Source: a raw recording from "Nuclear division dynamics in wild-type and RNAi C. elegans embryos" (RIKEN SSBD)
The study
A collection of 3D time-lapse DIC recordings of early C. elegans embryos, either wild type or with one gene silenced by RNAi, made to measure nuclear division dynamics.

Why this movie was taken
It is an untreated wild-type (N2) recording, one of the set with which RNAi embryos can be compared. It was not chosen for a particular event. Imaging is label-free DIC: there is no fluorescent marker, and contrast comes from optical differences within the embryo. The six panels are six focal planes of the same embryo, 3.5 µm apart, in reading order, so a nucleus can pass from one panel to the next. It is not a projection, and anything between planes may be missed. Scale 0.158 µm per pixel. There are 180 frames, 40 s apart, from 0 to 119.3 min; time zero is the start of recording, and time since fertilisation is not recorded. Anterior is not marked. Each frame was shrunk and divided by its median brightness, so overall brightness cannot be compared between frames. 23 frames are missing and appear black; these are gaps in the copy, not events.

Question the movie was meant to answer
When and where do nuclei divide in an unperturbed early embryo, and how do their number, position and timing change over the recording?

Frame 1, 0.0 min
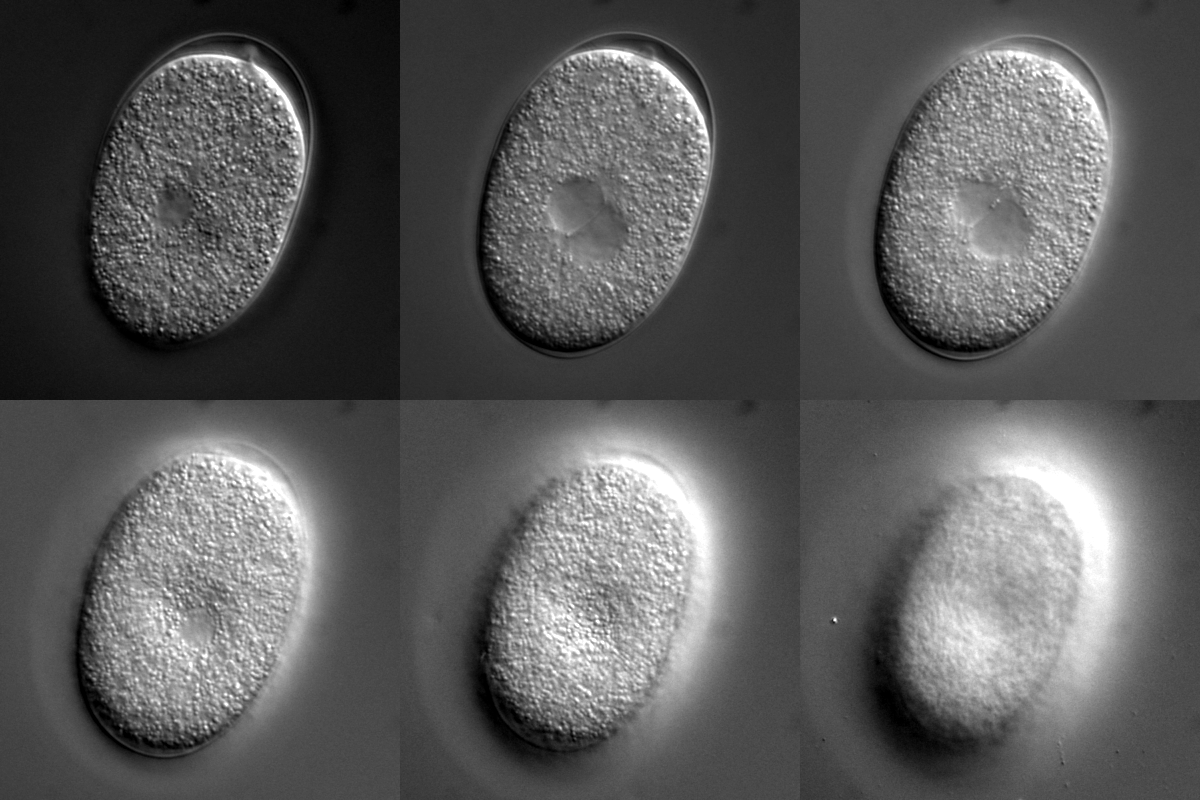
The system is a one-cell *C. elegans* embryo, a fertilised egg inside a rigid eggshell, with cytoplasm packed with yolk granules and other organelles. Nuclei exclude these granules, so in DIC they appear as smooth discs without any label. Normally the egg and sperm pronuclei meet toward the posterior, then microtubules from the sperm-derived centrosomes and cortical dynein centre the pair and turn it onto the long axis. PAR proteins polarise the cell, so the first spindle shifts posteriorly and cleaves it into a larger AB and a smaller P1, whose descendants divide on different clocks. This untreated recording gives the normal timing and positions against which RNAi embryos can be compared.

Now the zygote is between pronuclear meeting and first mitosis. Two large pronuclei press together near mid-embryo, sharply separated by a boundary, and span several focal planes. Their intact outlines mean the envelopes have not visibly broken down, and the smooth cell margin shows no cleavage furrow. The pronuclei lie roughly side by side across the egg, so the boundary between them runs within about 20° of the long axis; because the centrosomes usually sit at its ends, rotation is probably nearly complete. A small body in the gap under the shell at one end may be a polar body, which would tentatively make that end anterior.

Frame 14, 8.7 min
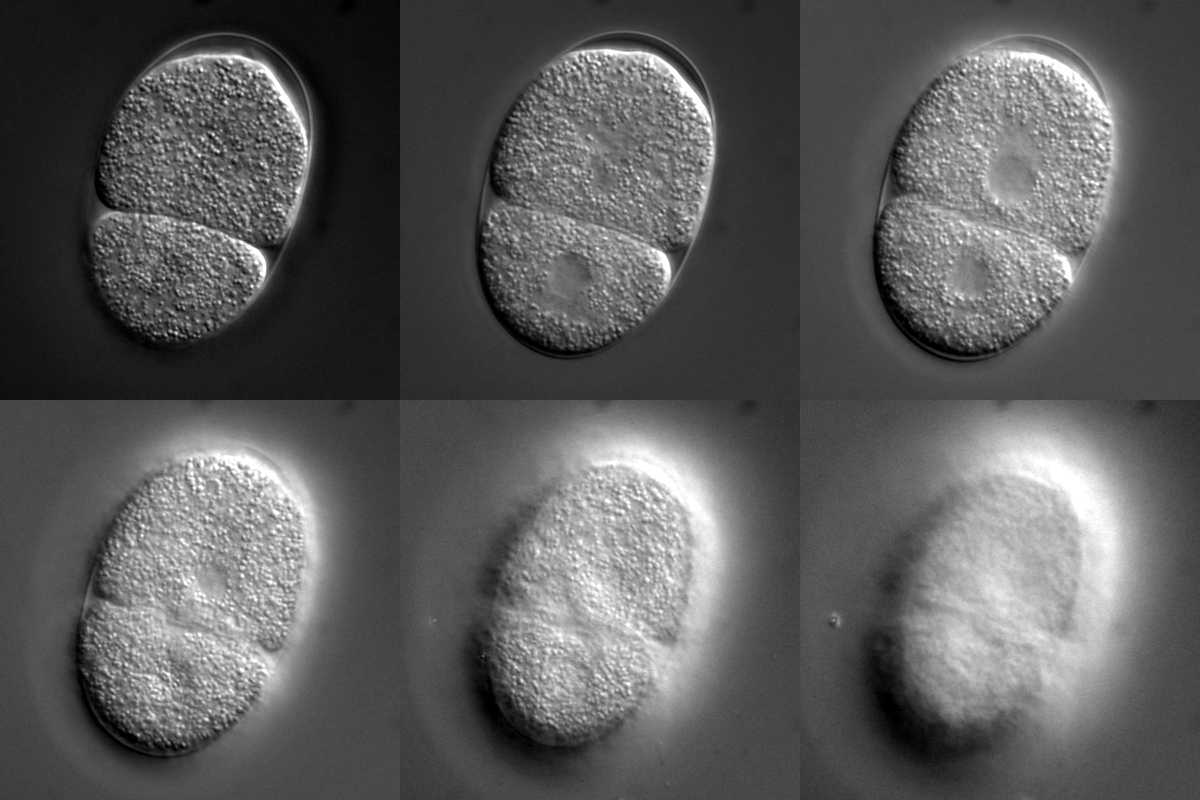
The zygote has completed its first mitosis and unequal cleavage, and both daughters are now in interphase. By 1.3 min the pronuclear pair had compacted into a rounder clearing, and by 2.7 min its sharp outlines had faded into a patch elongated along the long axis. This fits envelope breakdown and spindle assembly after the rotation finished.

Anaphase probably falls between 3.3 and 4.7 min: by 4.7 min granule-poor zones, probably spindle poles and their asters, lay toward the two ends, and the margin had already dented off-centre. By 5.3 min the furrow cut in from both flanks, deeper on one, and by 6.0 min a partition separated two unequal cells. The off-centre cut fits posterior spindle displacement, presumably from stronger cortical dynein pulling posteriorly. The larger cell lies at the end with the putative polar body, strengthening its identification as anterior AB; the smaller is P1.

Small nuclei appeared in both cells at 7.3 min and enlarged by 8.7 min, as reassembled envelopes probably import protein and chromatin decondenses. Neither cell has re-entered mitosis, so their cycle difference is not yet visible.

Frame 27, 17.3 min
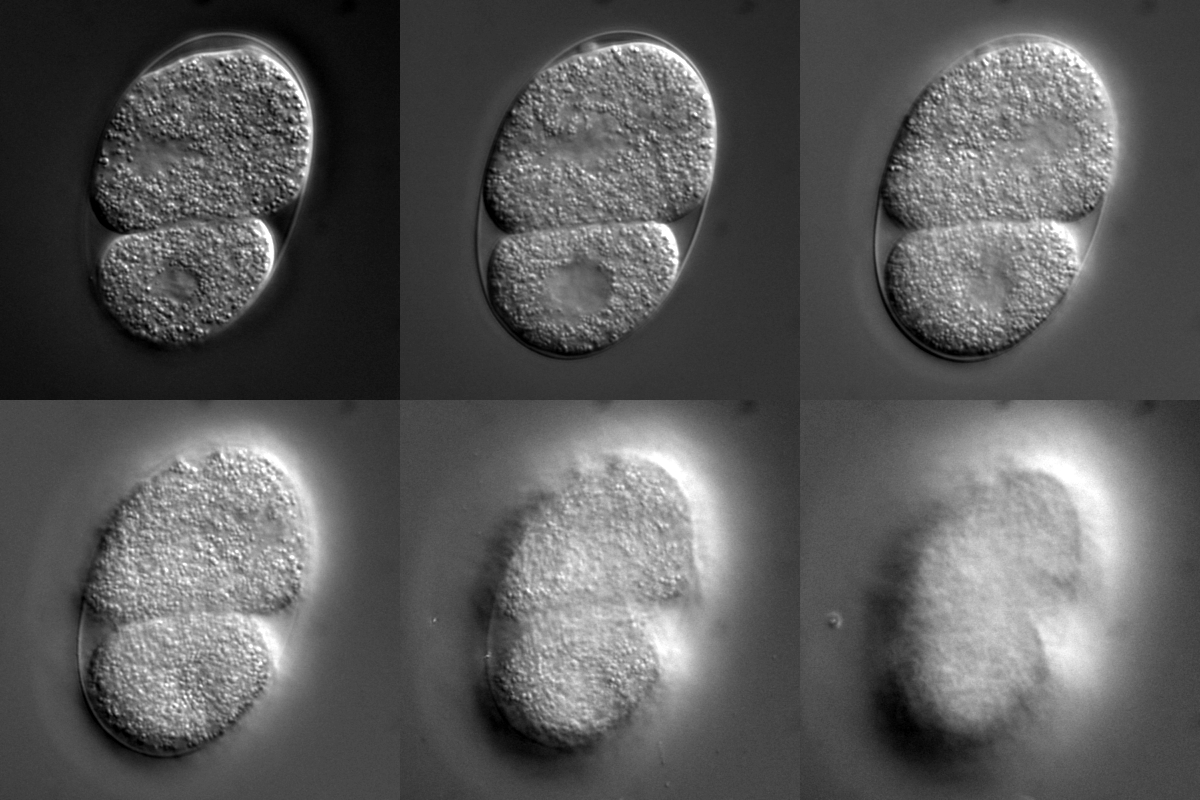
The larger cell has entered mitosis first, which strengthens its identity as AB, while P1 still holds a nucleus. Both nuclei swelled through interphase as AB rounded up and bulged into P1, probably from rising cortical tension. AB's nucleus was still smooth and round at 14.7 min but small and ragged by 16.0 min, fitting envelope breakdown. By 17.3 min two granule-poor zones lie on opposite sides of AB at different depths, so its spindle is probably in anaphase, roughly across the long axis and tilted through the planes. AB has widened along that line and its border with P1 has flattened; no furrow is clear.

P1's nucleus is now broader side to side with a softer outline, so it is probably nearing breakdown. This is the first visible cycle difference. In other work, AB's lead comes from its larger share of PLK-1 and CDC-25, plus stronger replication-checkpoint delay in P1. P1's spindle should align with the long axis, but that is not yet visible.

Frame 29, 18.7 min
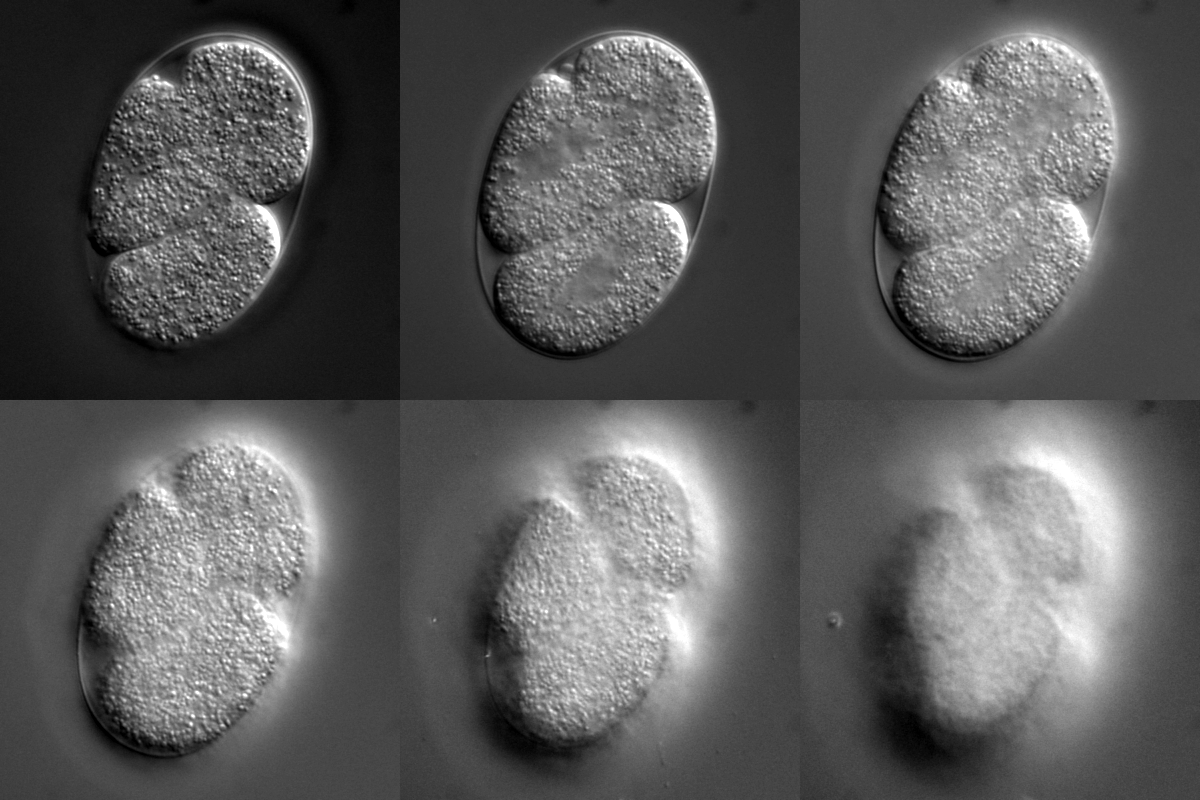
AB is now in cytokinesis, confirming the inferred anaphase: its margin dented on the side away from P1 at 18.0 min, and by 18.7 min that dent is a deep furrow. The furrow cuts far between the lobes in deeper planes, but the lobes still look joined in middle ones, so division is incomplete and ingression is lopsided. An RhoA-driven actomyosin ring probably powers it, closing mainly from the free surface.

AB has also skewed as it divides. One lobe leads toward the anterior (probably future ABa), while the other lies back against P1 (probably future ABp), and their border with P1 has tilted. An elongating spindle confined by the shell probably tips this way, aided by chiral cortical flows known from other work; this tilt normally sets the dorsal-ventral axis.

P1 has followed into mitosis. Its sharp nuclear outline faded at 18.0 min and became a narrow oblique clearing by 18.7 min, fitting envelope breakdown and spindle assembly, only a few minutes after AB.

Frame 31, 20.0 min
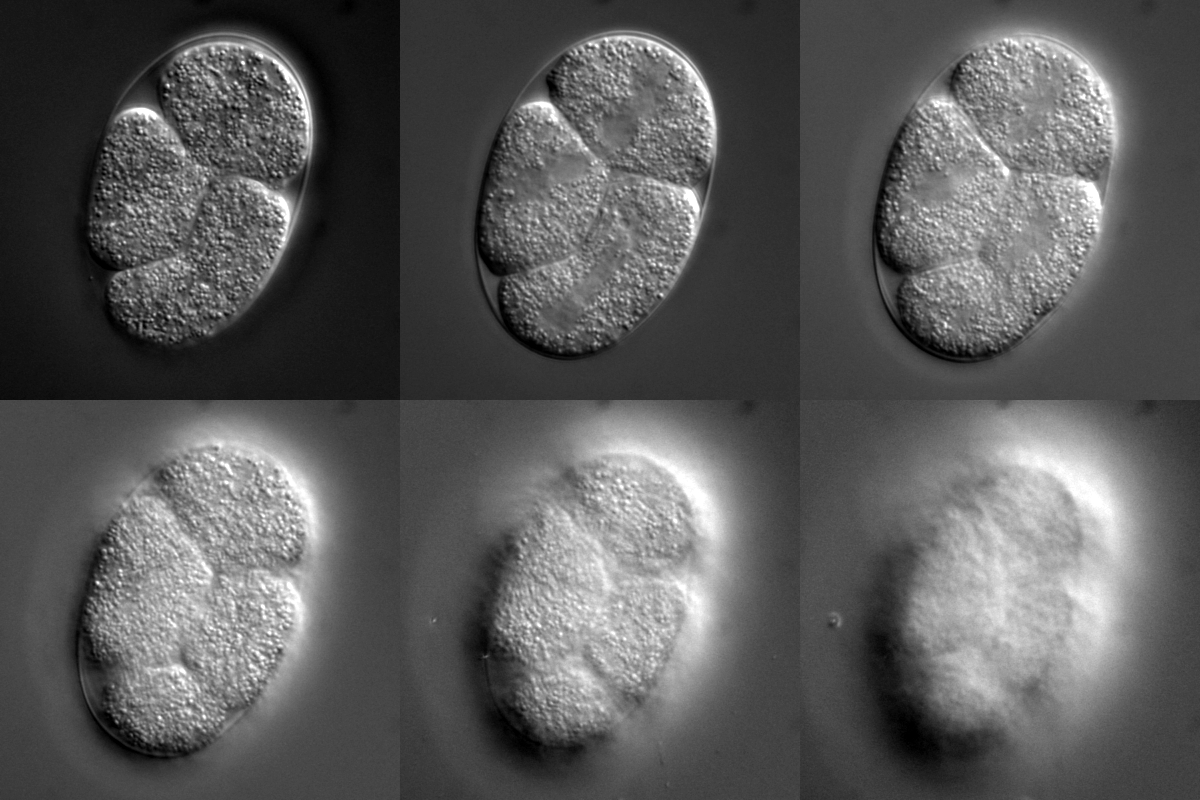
AB has finished its visible cleavage, and P1 is now elongating through anaphase and beginning to divide. The AB furrow had cut through the deeper planes by 19.3 min while the lobes stayed joined in the shallower ones. By 20.0 min a sharp boundary separates probable ABa from ABp throughout the readable planes, supporting lopsided ring closure, although DIC cannot show whether abscission is complete.

P1 has stretched obliquely along the embryo, with granule-poor zones toward its two ends, as expected if its spindle poles are separating. In deeper planes a cleft beside ABp already divides future EMS from the smaller, posterior future P2, while shallower planes show one continuous cell. Pressure from ABp may deepen the bend, but the cleft probably marks furrowing too.

ABp has slid posteriorly as P1's anterior half advances along the opposite side. Crowding within the shell probably helps drive this rhomboid packing, tentatively marking ABp's side as dorsal and future EMS's as ventral.

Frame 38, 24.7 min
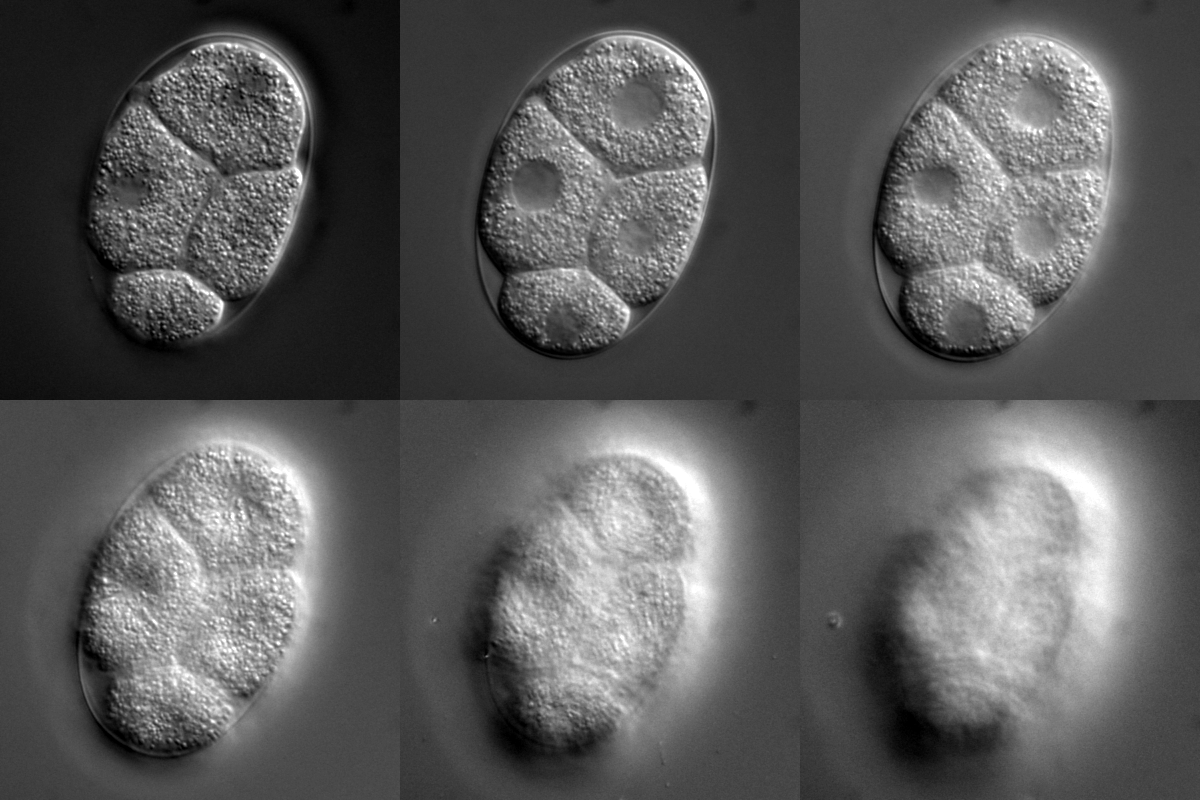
P1 has finished its visible cleavage, and the embryo is now at the four-cell stage with every cell in interphase. By 20.7 min a boundary separated EMS from the smaller P2 in the shallow planes too, so P1's furrow, like AB's, closed unevenly through depth.

Nuclei reform in division order. Small discs are visible in ABa and ABp by 20.7 min, with clear ones in EMS and P2 by 22.7 min, so the AB lead has carried into this cycle. All four have since enlarged, probably by nuclear import, and the AB nuclei have shifted to deeper planes, perhaps as centrosomal microtubules recentre them.

The cells have also relaxed from mitotic rounding: ABa and ABp have spread along their shared border, narrowing the gap under the shell. P2 now touches ABp and EMS but not ABa in the readable planes. In other work, these contacts carry P2's Notch ligand APX-1 to GLP-1 on ABp and its Wnt signal to EMS; DIC shows only the contacts.

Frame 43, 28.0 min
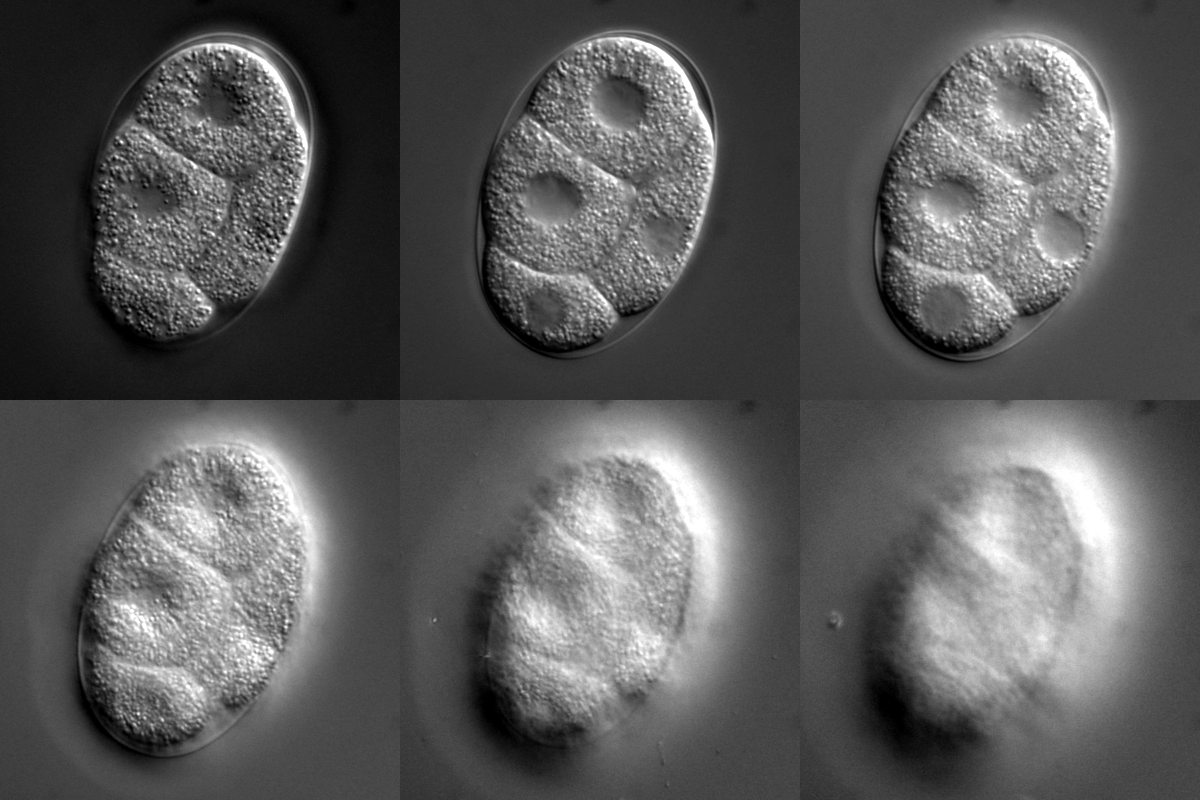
The embryo is still at four cells, with late interphase nuclei growing and blastomeres remodelling their contacts before the next round. All four nuclei still have distinct outlines and no cell has a furrow, so none has visibly entered mitosis. P2's nucleus has enlarged clearly since 24.7 min, which fits continued nuclear import and S phase.

The main change is packing. ABp, the AB daughter that lay back against P1, has pushed its nucleus and much of its volume into the embryo centre, between ABa and P2. EMS, opposite it, has narrowed along the shell, its nucleus displaced toward the free surface, while P2 has shifted toward ABp's side. The borders tilted progressively through 26.7 min, so this is gradual. Changing cortical tension and adhesion inside a confining shell probably drive it. A slight roll of the whole embryo could contribute, but the ABp and EMS nuclei keep to nearly the same focal planes, which makes a large roll unlikely.

Both identities follow from unbroken descent since the AB and P1 cleavages. In the normal order ABp divides nearly together with ABa, before EMS.

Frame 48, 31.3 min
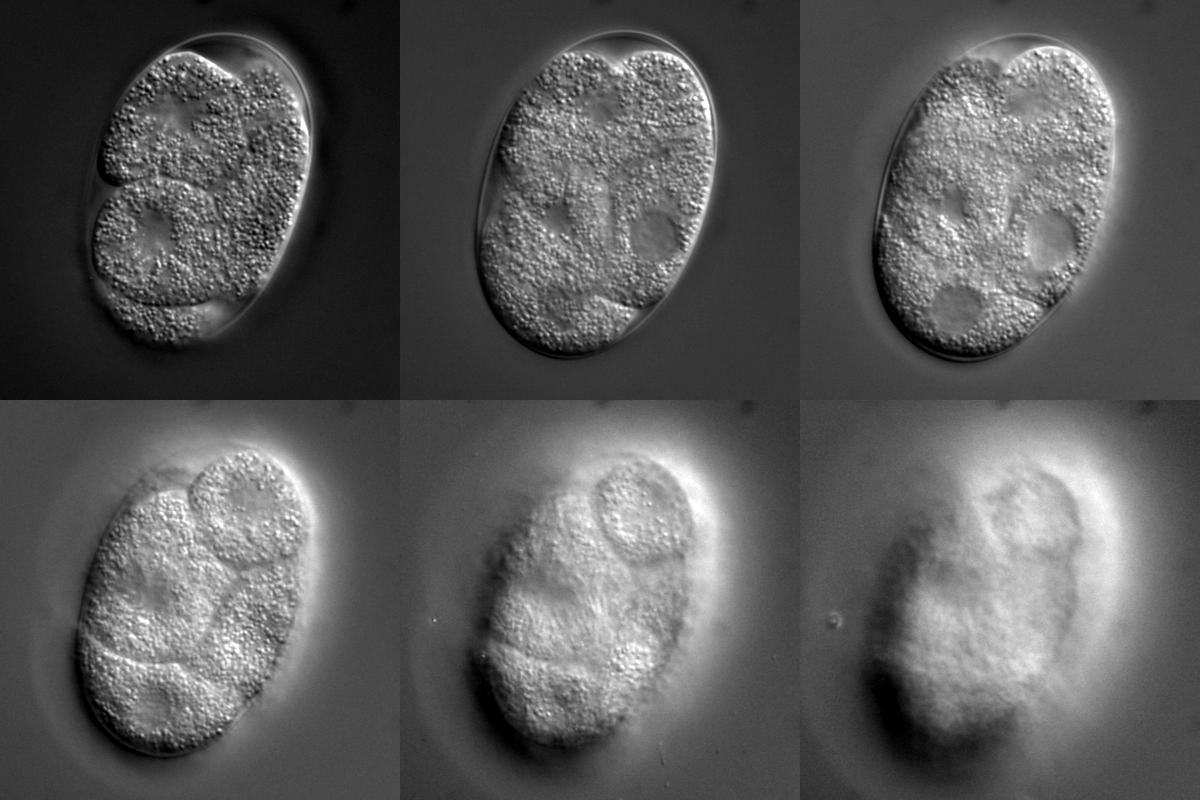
ABa and ABp have entered mitosis together, ahead of EMS and P2, as expected for sisters that share the AB clock. The two AB nuclei were still large and smooth at 28.7 min but small and ragged by 30.0 min, fitting envelope breakdown. EMS, along the opposite shell, and P2 still have sharply outlined nuclei, so the lineage clocks remain staggered.

By 31.3 min ABa is in cytokinesis. A notch indents its anterior margin, and one daughter has rounded up in the deeper planes while the other lies in the shallow ones. ABp has granule-poor zones at different depths, the shallow one ringed by radiating granules like an aster, so it is probably in anaphase or later; its furrow is not clear.

Both divisions therefore run largely through depth, along the future left-right axis. The deep half of ABp lies slightly more anterior, probably reflecting the chiral cortical flows that normally skew left AB daughters forward, although DIC cannot show those flows.

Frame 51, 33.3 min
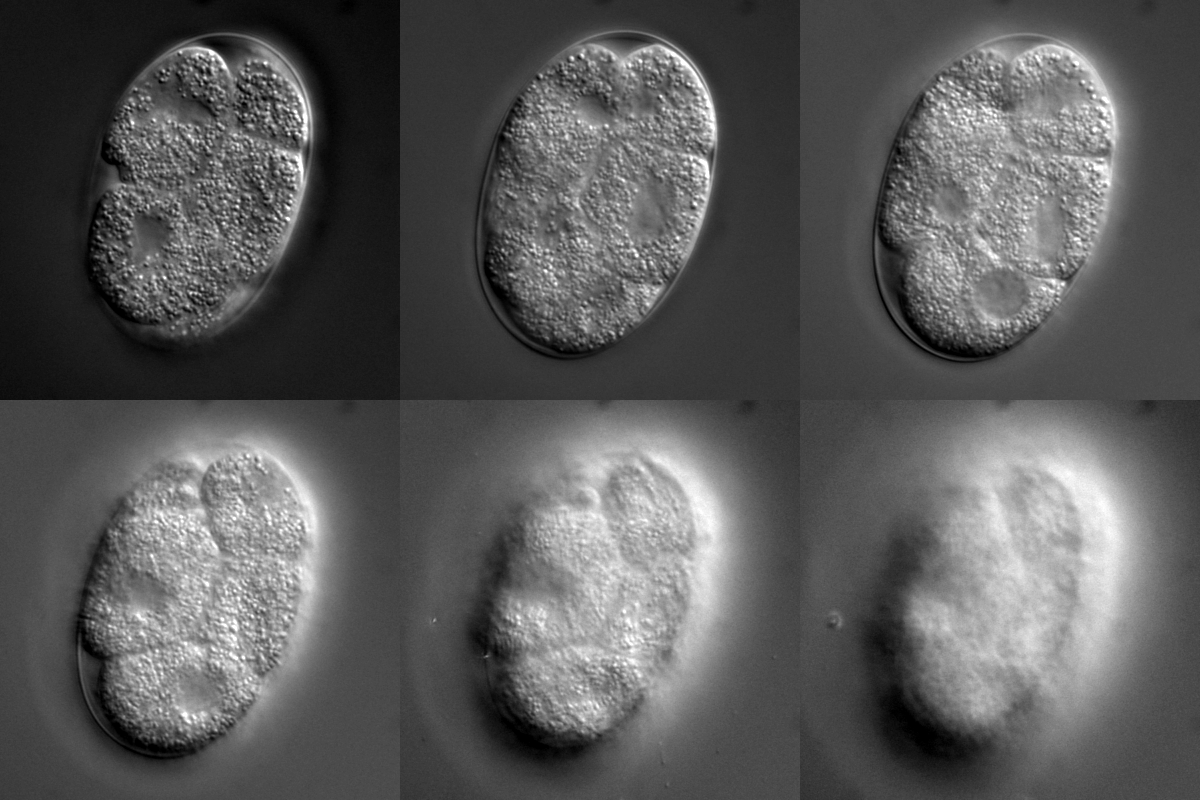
EMS has now entered mitosis, about two to three minutes after the AB pair, while P2 is still in interphase. Its round nucleus softened after 32.0 min and by 33.3 min is a narrow clearing stretched along the embryo's long axis, fitting envelope breakdown and spindle assembly. EMS has also bulged inward, probably by mitotic rounding. In other work, Wnt and Src signals from P2 orient this spindle so that the division separates anterior MS from posterior E. The alignment fits, but DIC cannot show the signals.

ABa has furrowed much further, its cleft now visible through most planes. Smooth clearings in both AB lineages suggest nuclei are reforming, although ABp's furrow, running largely through depth, is still hard to trace. Its shallow half has spread posteriorly over P2, preserving the skew.

P2's sharply outlined nucleus has shifted toward EMS, and its cell has drawn away from the shell on ABp's side. This may reflect P2's known polarity reversal, though displacement of the whole cell contributes.

